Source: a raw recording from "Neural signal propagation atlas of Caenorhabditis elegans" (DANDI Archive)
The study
The authors stimulate head neurons of C. elegans one at a time with light while imaging calcium across the head, to measure how activity passes between neurons and compare this with the anatomical wiring.

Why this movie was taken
It is one of many recordings made for the atlas, not chosen for what it shows; it may be uneventful. Worm 10 is an immobilized, awake young adult, wild-type background (AML462), with nuclear GCaMP6s (brighter = more calcium) and a light-activated actuator (GUR-3/PRDX-2) in its neurons. Small spots are neuronal nuclei; much larger blobs are probably not neurons. Left: fluorescence. Right: dF/F against the first 7 s, orange up, blue down, saturating at +/-60%, each frame averaged with the one before; movement gives paired orange and blue edges. Two-photon pulses: aimed at CEPV at 7.3-7.8 s, and at an unidentified neuron at 38.1-38.6 s. A ring marks the aim from 3 s before each pulse, red during it; a flash only during a pulse can be artefact. 119 frames, 2 per second, 0-58.99 s, an excerpt. Each is a maximum projection of about 25 planes, so depth is lost. No motion or bleaching correction; scale not recorded.

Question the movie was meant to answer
Does calcium change in the targeted neuron or in other neurons after each pulse, and if so where, when and in which direction?

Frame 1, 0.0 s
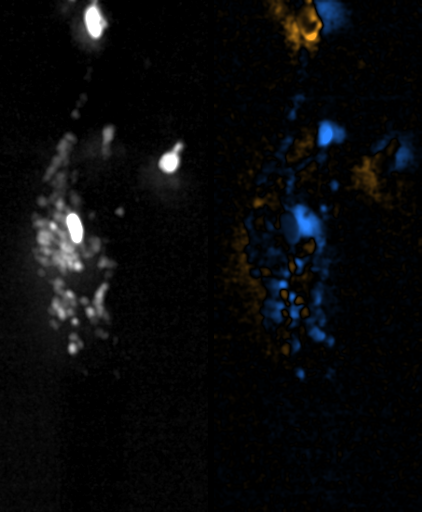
This is the head nervous system of an awake, immobilized worm, whose ganglia lie around the nerve ring, a neuropil where most head neurons exchange signals. The crowded small spots are neuronal nuclei, in two groups separated by a sparser gap where the ring probably passes. A thin file of nuclei beyond the larger group may lead into the ventral cord, which would put the nose at the opposite end. The few much larger, near-saturated bodies are probably not neurons; coelomocytes are one possibility.

C. elegans neurons mostly use graded potentials. Depolarization admits calcium through voltage-gated channels, and signals spread by chemical synapses, gap junctions and diffusing neuromodulators. Nuclear GCaMP6s follows this with some delay. Light on GUR-3/PRDX-2 should depolarize the target, first CEPV, a dopaminergic mechanosensory neuron; CEPs respond to gentle nose touch and have gap junctions with RIH (PMC3145979). The test is whether calcium changes there or in partner cells.

No stimulus has been given. Many nuclei, especially in the group nearer the probable nose, read below their 7 s average, but gains and losses sit side by side there, and the large non-neuronal bodies change as strongly as the neurons. This single depth sweep has no earlier one to average with, so its choice of planes probably explains most of the pattern, and coordinated low calcium cannot be inferred.

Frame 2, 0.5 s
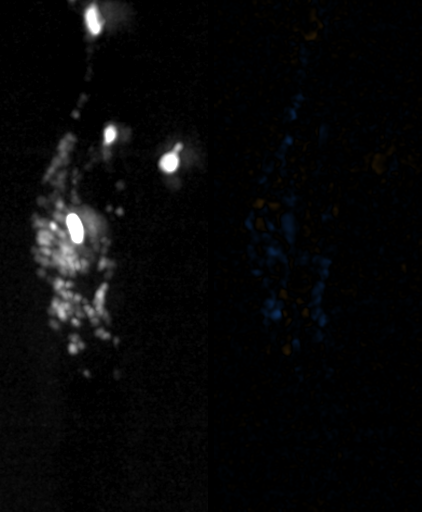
The head neurons are close to their resting baseline, and the near-total loss of the earlier pattern within half a second is probably not a calcium event. Neuronal nuclei, the large non-neuronal bodies and the diffuse haze beside them all return toward baseline together, and several small nuclei and a broad dim body beside the brightest one appear where almost nothing was seen before. Neurons and unrelated cells would not be expected to load calcium in unison this fast, and nuclear GCaMP6s is slow. The well-resolved bright bodies have barely moved, so the two volumes probably sampled different depth planes, and averaging them cancels most of the apparent change.

What remains is a faint deficit in nuclei of the group nearer the probable nose and along the file toward the ventral cord. This could be slightly lower calcium or a small residual shift. With no pulse delivered yet, this is the more reliable pre-stimulus state for judging CEPV.

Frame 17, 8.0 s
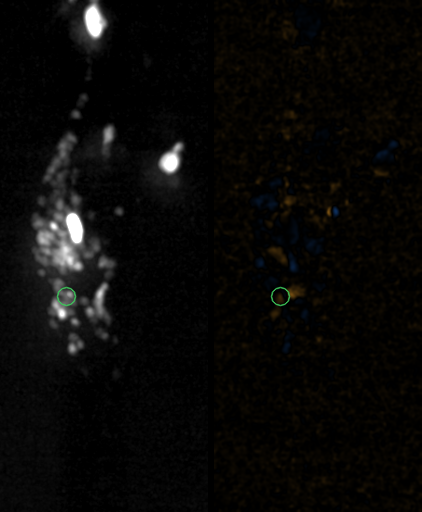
CEPV has just received its pulse, but no convincing calcium response has developed. Its target site, at the nerve-ring edge of the group nearer the probable nose, shows only a faint gain inside the ring and a slightly stronger patch beside it, while the nucleus looks much as it did at 7.0 s. The whole field, including areas without cells, also gained signal, and this measurement averages in the pulse volume at 7.5 s, where the target site flashed and then dropped back at once, so pulse light probably explains most of both. A real rise could still be too small or too slow for nuclear GCaMP6s to report within half a second.

Elsewhere, scattered gains and losses among nuclei of the larger group were already present at 7.0 s, so CEPV did not cause them. One patch at that group's nerve-ring side had been rising slowly since the start of the movie, which suggests a neuron becoming active on its own. Paired edges on one small isolated nucleus suggest slight head movement.

The broad dim body seen at 0.5 s recurs at 5.5 s and is missing between, so successive volumes alternate in the depths they sample.

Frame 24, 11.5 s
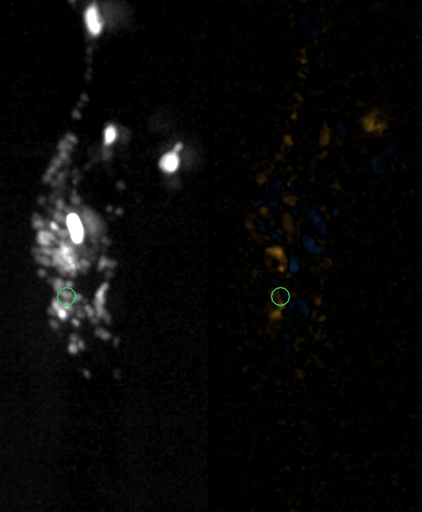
CEPV still shows no convincing calcium rise 4 s after its pulse. The gains inside and beside its target ring at 8.0 s are gone by 9.0 s, along with the field-wide brightening, so pulse light explains them better than slow nuclear GCaMP6s. A weak or brief response remains possible.

One or a few neurons at the nerve-ring side of the larger group are becoming active. They were already rising before the pulse, dip at about 8.5 s, then climb to about 30% above baseline by 11.0-11.5 s. Both alternating depth samples show the rise while the ganglion moves sideways by far less than a nuclear width, so calcium entry fits better than posture. A rise that began before the light is probably spontaneous, not spread from CEPV. A bright nucleus beside them loses signal over the same seconds.

Nuclei just noseward of CEPV and, by 11.5 s, the file toward the ventral cord brighten only faintly. A diffuse, probably non-neuronal body also appears near the isolated large one, so a small depth change may contribute to these weaker gains.

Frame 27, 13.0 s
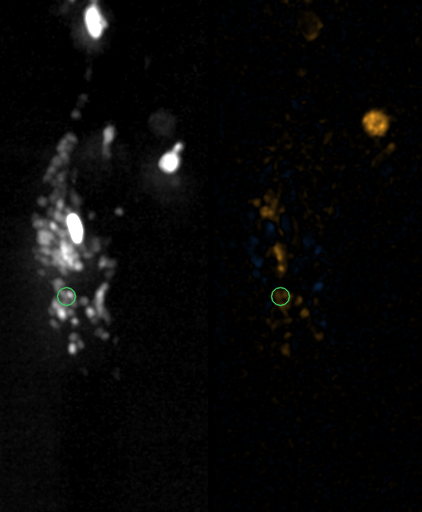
CEPV now shows a faint gain inside its target ring, but 5 s after its pulse this is weak evidence of depolarization. One nucleus in the ring looks brighter at 12.0 and 13.0 s and dimmer at 11.5 and 12.5 s, following the alternating depth sampling, and several small nuclei noseward of it gain at the same time. A slow CEPV response with recruited neighbours is possible, but not separable from movement here.

In the larger group, the neurons at the nerve-ring side keep their gain of about 30%, now drawn out as a narrow strip. They hold it in both depth samples, as a neuron with sustained calcium would. Around 12.5 s further gains appear at the group's ventral-cord end, while nuclei on both flanks lose signal. For these a small roll or depth shift fits better than opposing calcium changes, because a diffuse, probably non-neuronal body becomes a full round disc and tissue around the farthest large body brightens too. The ventral file's brightening has largely faded, so it was not sustained activation.

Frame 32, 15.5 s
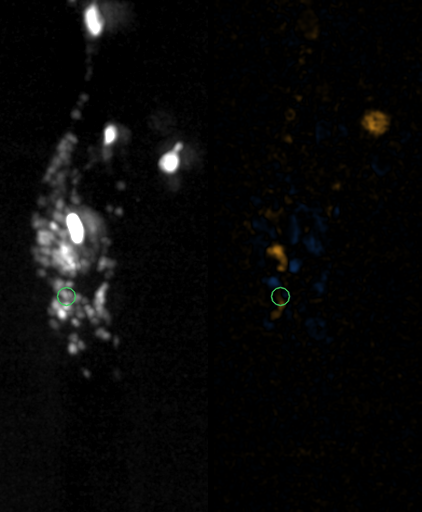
CEPV still shows no response that can be tied to its pulse. The faint averaged gain in its target ring has nearly gone by 15.0 s, leaving a thin sliver at its noseward edge. In one of the two alternating depth samples, one of the two nuclei in the ring has held about a quarter more signal since 12.5 s, but the other nucleus does not, and the neighbour just noseward shows a similar one-sided gain, so a small depth shift is at least as likely as a late, weak depolarization. Several small neurons on the opposite flank read below baseline by 15.0 s.

One or a few overlapping neurons at the nerve-ring side of the larger group behave differently. Their gain of about 30% persists in both depth samples and becomes more compact through 15.5 s, while the gain at the group's ventral-cord end fades. A sustained, probably spontaneous calcium rise fits this well. The bright nucleus beside them keeps losing signal, which could be falling calcium or slow movement out of the sampled depths. The probably non-neuronal disc fades only partly, so the head has probably not returned to its baseline position.

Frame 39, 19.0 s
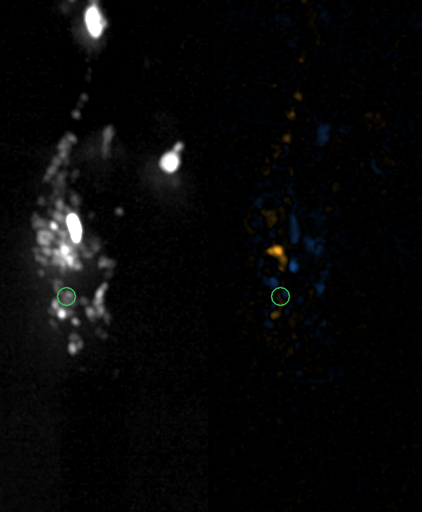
One or a few neurons at the nerve-ring side of the larger group have raised their calcium further, to roughly 35-40% above baseline. The gain persists through alternating depth samples and by 18.5-19.0 s is concentrated in a compact area over a distinctly bright nucleus. Meanwhile the probably non-neuronal disc fades almost to baseline, so whatever brought it into view does not explain this gain. The rise is slow and, having begun before the CEPV pulse, is probably spontaneous. The adjacent nucleus keeps darkening, which may be falling calcium or slow drift in depth.

Several nuclei in the file toward the ventral cord gain as separate, largely unpaired spots from about 18.0 s, which could reflect shared motor-circuit input. The loss in a large body nearby leaves room for movement or depth sampling.

CEPV's ring shows only a faint averaged gain, with no clear response over 11 s after its pulse. One nucleus just noseward gains again, too late and isolated to assign to CEPV.

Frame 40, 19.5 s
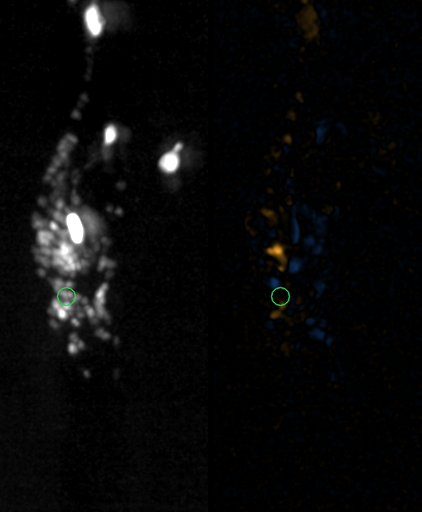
The slow gain in one or a few neurons at the nerve-ring side of the larger group continues at nearly the same strength, keeping a calcium rise plausible, while CEPV remains close to baseline 12 s after its pulse. Two dim nuclei are now distinguishable inside the target ring, so a weak signal there could not be assigned to CEPV alone.

The raw image changes far more than calcium does. The broad dim body returns, a large body near the ventral file turns from a faint streak into a compact bright one, and extra nuclei appear in both ganglia. This is the alternating depth sampling again, not neurons switching on together.

Several nuclei on the flank opposite CEPV, toward the nose, read further below baseline, while the farthest large body gains a diffuse patch. Falling calcium is possible, but a slight tilt or depth shift is at least as likely. The ventral file's separate gains persist more weakly, so shared motor-circuit input remains only a guess.

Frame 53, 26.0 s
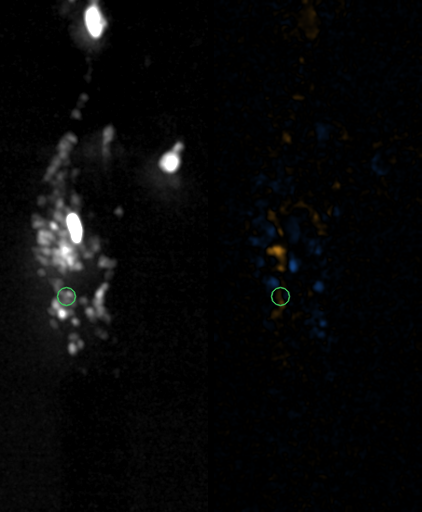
One or a few neurons at the nerve-ring side of the larger group are holding their gain rather than building it. It stays compact through both depth samples and is only slightly weaker by 26.0 s, as a sustained, probably spontaneous depolarization would produce; C. elegans neurons can hold graded plateaus for many seconds. The adjacent nucleus is still darkening, by now about 45-50% below baseline in the depth sample that shows it best. A shift held since baseline would not keep deepening, so falling calcium or a slow drift in depth is more likely.

Nuclei along the file toward the ventral cord gain as a chain, clearest around 21.5-23.5 s, then weaken. Shared motor-circuit input is possible, though a slight sideways shift of the file could do the same.

The losses I noted noseward, on the flank opposite CEPV, ease to about baseline by 20.5 s and are back by 25.0 s. That is fast for nuclear calcium and favours movement. CEPV's faint gain, 18 s after its pulse, is no clear response.

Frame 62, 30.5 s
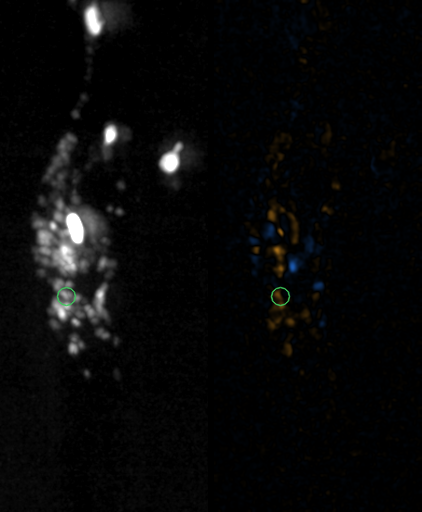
Neurons noseward of CEPV drift together from mixed gains and losses to mostly faint gains. From about 29.0 s several nuclei brighten slightly, right to the group's nose end, while losses on the opposite flank shrink. Shared input or a diffusing neuromodulator could raise calcium this slowly. However, the larger group's cord end also gains, and a curved strip reappears beside its large bright body by 30.0 s, so a small posture change is at least as likely.

CEPV's site shows a slightly clearer gain by 30.0-30.5 s, but 23 s after its pulse and shared with its neighbours, it is not evidence of a direct response.

The neurons at the larger group's nerve-ring side still hold their gain, though it weakens and narrows by 30.5 s. This would fit a plateau beginning to decay. The adjacent loss keeps deepening, so a fixed shift held since baseline fits poorly, though slow drift in depth could still act on both. The ventral file's chain of gains returns around 27.0-28.0 s and then weakens again, which makes slow sideways movement or fluctuating motor-circuit activity more plausible than lasting activation.

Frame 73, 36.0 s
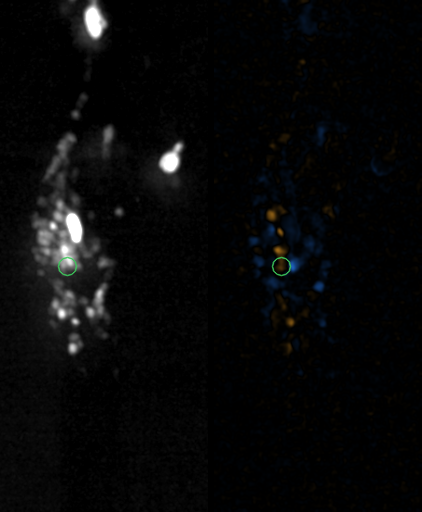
The aim has moved to an unidentified neuron at the nerve-ring edge of the larger group, but the next pulse is still about 2 s away, so this is its resting state. That baseline is not flat. The target site already carries a gain, about 20% at 32.5 s and 33% by 35.5 s in the depth sample that shows it best, beside the neurons with the long-lasting gain on one side and the persistent loss on the other, so a small change after the pulse could easily be misread.

The long-lasting neighbours keep a compact gain of about 30% in both depth samples, lower than at 24 s but steady since 30.5 s, as a long graded plateau would be. Two nuclei toward the cord end have begun a slow climb of their own, about 30% above baseline with no pulse near them in time. The adjacent nucleus has darkened to about 60% below baseline in one depth sample.

The broader gains noseward of CEPV weaken by 32.5 s, partly return, and shrink to a few spots by 36.0 s. Such quick reversals fit small movements better than a slow neuromodulator. One nucleus in CEPV's former ring still reads slightly high in one depth sample, but nearly 29 s after the pulse this is no demonstrated response.

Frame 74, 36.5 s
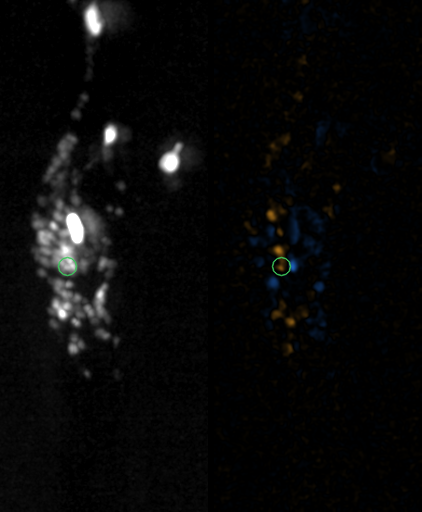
The head neurons are still in their pre-pulse state, about 1.6 s before the second stimulus, and show no convincing new calcium event. The broad dim body, the compact large body near the ventral file and many extra nuclei reappear together, which is the alternating depth sampling rather than neurons switching on in unison.

The target's faint gain persists, but its ring now encloses mottled, overlapping signal where one brighter patch sat at its edge. More than one nucleus may therefore contribute, and a post-pulse change could not be assigned confidently to a single neuron. The neighbouring neurons with the long-lasting gain hold it, as does the adjacent loss, so a graded plateau and a held shift remain unresolved.

Noseward gains partly return and the ventral file brightens slightly, while a nucleus just noseward of the target reads lower. Mixed changes within half a second are too fast and patchy for a shared slow input, and favour sampling or movement.

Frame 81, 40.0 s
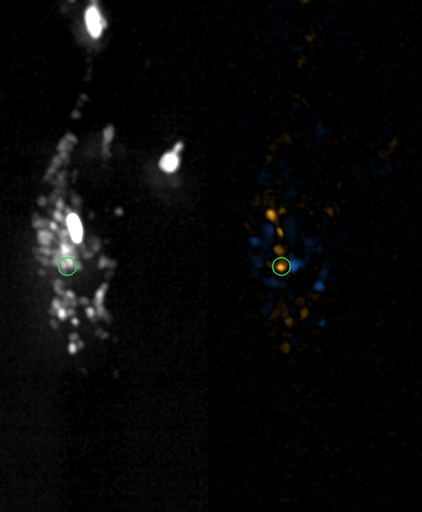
The unidentified target neuron is probably depolarizing after its pulse, the first convincing stimulus-linked calcium rise in this movie. In the depth sample that shows it best, its signal steps from about 50% to 100% above the starting baseline in the pulse volume and is still there at 39.5 s, when the stray light is gone; the other depth sample shows a smaller rise. CEPV's site flashed only during its own pulse, so light alone probably does not leave such a lasting, compact signal. GUR-3/PRDX-2 activation followed by calcium entry would. The target had been creeping up for several seconds beforehand, and overlapping nuclei leave the size of the rise and the identity of the cell uncertain.

Spread to partner neurons is not yet established. A patch on the larger group's outer flank, beside the target, gains only about 15% by 39.5-40.0 s. A nucleus at the cord end jumps from about 35% to over 60% above baseline by 40.0 s, possibly through indirect input, but it was already climbing before the pulse. The neighbouring long-lasting gain changes little and the loss beside the target persists. Noseward gains become weaker and more diffuse, which gives no sign of recruitment there.

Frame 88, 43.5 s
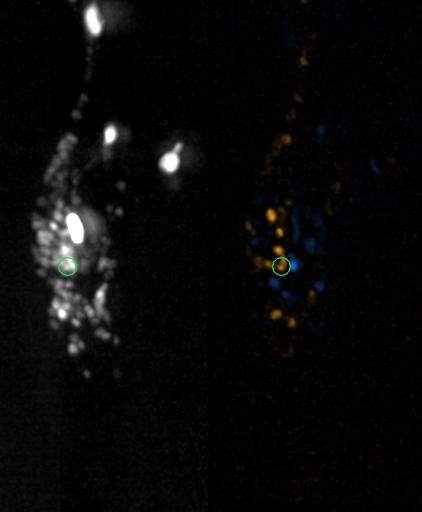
The targeted neuron's calcium rise is probably now decaying. In the depth sample that shows it best, its gain falls from almost 100% above baseline at 40.5 s to about 70% by 43.5 s, over 5 s after the pulse and still above its pre-pulse level. A rise that outlasts the light by seconds and then subsides fits depolarization followed by calcium clearance and strengthens the case for a direct response.

At 40.5-41.5 s many other neurons gain together, through the noseward group to its nose end and at the larger group's cord end, and most lose the gain by about 43.0 s. Recruitment 2-3 s after the pulse could do this, but a similar shared, quickly reversing gain came at 12.5-13.5 s and weaker ones came unprompted, so movement in depth is at least as likely. At about 43.0 s the isolated large body's curved edge of loss and the ventral file's chain of gains also suggest a small head shift.

The outer-flank patch beside the target behaves differently: it climbs from about 15-20% to over 40% by 41.5 s and then holds around 30%, and a nucleus farther out turns from loss to gain from 41.5 s. Its onset within 3 s of the pulse makes it the best candidate for delayed recruitment. The cord-end nucleus keeps its step to about 60-70%, and the long-lasting neighbour stays raised; neither follows the target's decline.

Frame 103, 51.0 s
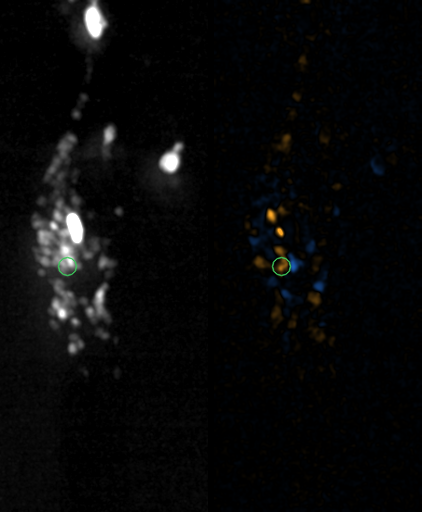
The targeted neuron is returning slowly toward rest, with reversals on the way. In the depth sample that shows it best, its gain falls from about 70% above baseline at 43.5 s to around 60-65% by 50.5-51.5 s, with brief recoveries near 46 and 50 s. A graded repolarization with slow calcium clearance could do this; overlapping nuclei and small shifts in depth could add the fluctuations.

On the larger group's outer flank, the patch next to the target holds a gain of about 30% to 50.0 s and then slips, while a nucleus farther out strengthens to about 50% by 48.5-50.0 s, well after the target's peak. The nearer patch remains the best candidate for recruitment, and the farther one could be a later step, though both emerged during a probable head shift.

The two compact gains toward the cord end do not just persist but grow, to roughly 80-100% above baseline by 50.5 s. Opposite trends in neurons so close to the target suggest that they follow their own activity, although one hugs the large bright body, so displaced light may contribute there.

Noseward neurons on the flank opposite CEPV turn partly from loss to gain after 48.5 s, while the isolated, probably non-neuronal body shows a wider loss. A small posture change explains both better than spreading input.

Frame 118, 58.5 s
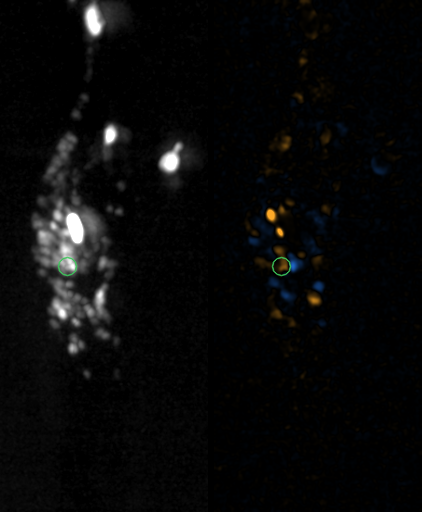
The targeted neuron's calcium probably completes most of its recovery in this interval. In the depth sample that shows it best, its gain falls from about 65% above the starting baseline at 51.5 s to 35-40% by 57.5-58.5 s, close to its level in the several seconds before the pulse. Slow repolarization with calcium clearance would fit: the excess signal decays with a time constant of roughly 11 s.

The outer-flank nuclei beside the target hold their gains to about 57.0 s and weaken alongside it. That keeps them the best candidates for recruitment through synapses or gap junctions, but a shared small shift could dim both.

The two nuclei toward the cord end do the opposite. Their displayed change looks constant because the stronger one has reached the limit of the display, but its raw signal climbs on, from about 80% to over 100% above baseline by 56-58.5 s, while the other stays near 80%. They look independent of the target's decline: slowly building spontaneous activity, or a drift in depth.

Noseward, one nucleus on the flank opposite CEPV gains more compactly, but an adjacent loss suggests movement. Gains on CEPV's side shrink.

Overall, the second pulse probably evoked a direct response; CEPV's response and downstream spread remain undemonstrated.

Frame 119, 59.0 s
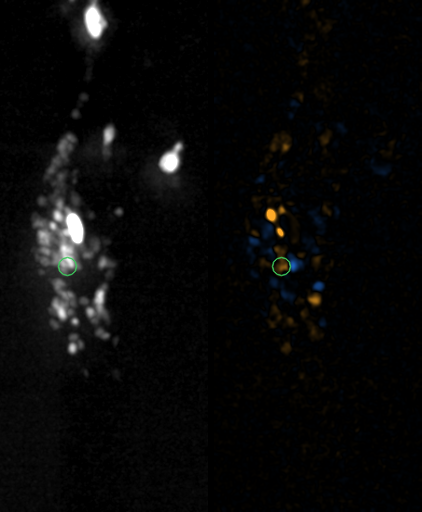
The target neuron's calcium has probably not changed in this last half second. Its ring still holds a modest gain nearly 21 s after the pulse, but a similar gain preceded the pulse, so the evoked part has probably almost gone. The signal inside the ring now lies toward its cord-side edge, and the broad dim body vanishes while the body near the ventral file dims. This is the alternating depth sampling, so it says little about which overlapping nucleus responded.

The outer-flank nuclei beside the target are now only slightly raised while the target roughly holds. Given the sampling change, this neither confirms nor excludes recruitment. The cord-end nucleus farthest from the target is at its highest, more than double its starting signal, and its partner and the loss beside the target persist; slowly building spontaneous activity or slow drift in depth fits these better than a response to the pulse. Noseward nuclei show more scattered faint gains, too abrupt to read as a spreading signal.

The movie therefore supports a probable direct response to the second pulse, no demonstrated response in CEPV, and no established downstream spread.

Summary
Head neurons of C. elegans exchange mostly graded signals through synapses and gap junctions in the nerve ring, and through neuromodulators. Depolarization admits calcium, which nuclear GCaMP6s reports with a delay. The apparent field-wide change at 0.0 s came from one unaveraged depth sweep: successive volumes alternate in the depths they sample. Sideways movement stayed far below a nuclear width, but small depth shifts complicate weak changes.

After the pulse at 7.3-7.8 s, CEPV's site flashed with the light and then showed only faint gains. One or a few neurons at the nerve-ring side of the larger group, already rising before that pulse, climbed to about 30% above baseline by 11.5 s, peaked near 40% at 19-24 s, and declined slowly to the end. This was probably spontaneous.

After the pulse at 38.1-38.6 s, the targeted neuron stepped from about 50% to 100% above baseline and recovered with a time constant near 11 s, close to its pre-pulse level by 58.5 s. Two nuclei toward the cord end, already climbing before this pulse, kept rising.

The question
The movie answers partly. CEPV showed no demonstrated change. Its signal at 7.5-8.0 s was pulse light. From 12.5 s one of the two nuclei in its ring read up to a quarter higher, but in only one depth sample, 5 s late, and alongside a neighbour.

The second target probably responded directly, upward, and outlasted the light by many seconds. Overlapping nuclei and a gain already creeping up before the pulse limit certainty about its identity and size.

Spread is not established. A patch on the outer flank beside this target gained about 15% by 39.5-40.0 s and over 40% at 41.5 s, held about 30% to 50 s, and had nearly faded by 59.0 s; it is the best candidate. A cord-end nucleus also stepped up at 40.0-40.5 s, but was already climbing. Many noseward nuclei gained together at 40.5-41.5 s and reversed by 43 s, as at 12.5-13.5 s, which suggests movement. No decrease can be assigned to either pulse.

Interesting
1. Two cord-end nuclei climbed from about 30% above baseline before the second pulse to about 80% and over 100% by 59.0 s, while the target faded. They may be slowly depolarizing spontaneously, or weakly activated by imaging light. Confidence is low to moderate, since one hugs the large bright body and drift in depth is not excluded. Motion-corrected recordings without pulses, with and without the actuator, would test this.

2. The second target rose within about one volume but took nearly 20 s to recover. This could be a slowly decaying graded potential, slow shut-off of the actuator, or slow calcium clearance. Confidence is low to moderate, given its unstable baseline. Repeated pulses of varied length, with voltage imaging or electrophysiology, would separate these.

3. A bright nucleus beside the nerve-ring-side plateau darkened steadily from the first seconds, before any pulse, to about 60% below baseline by 36 s in one depth sample, and stayed dark. Neighbours with opposite states, perhaps through inhibition, could produce this. A fixed sideways displacement would not deepen for half a minute, but slow drift in depth could. Confidence is low. A calcium-independent nuclear reference and identified neurons would distinguish these; synaptic-release mutants would then test inhibition.

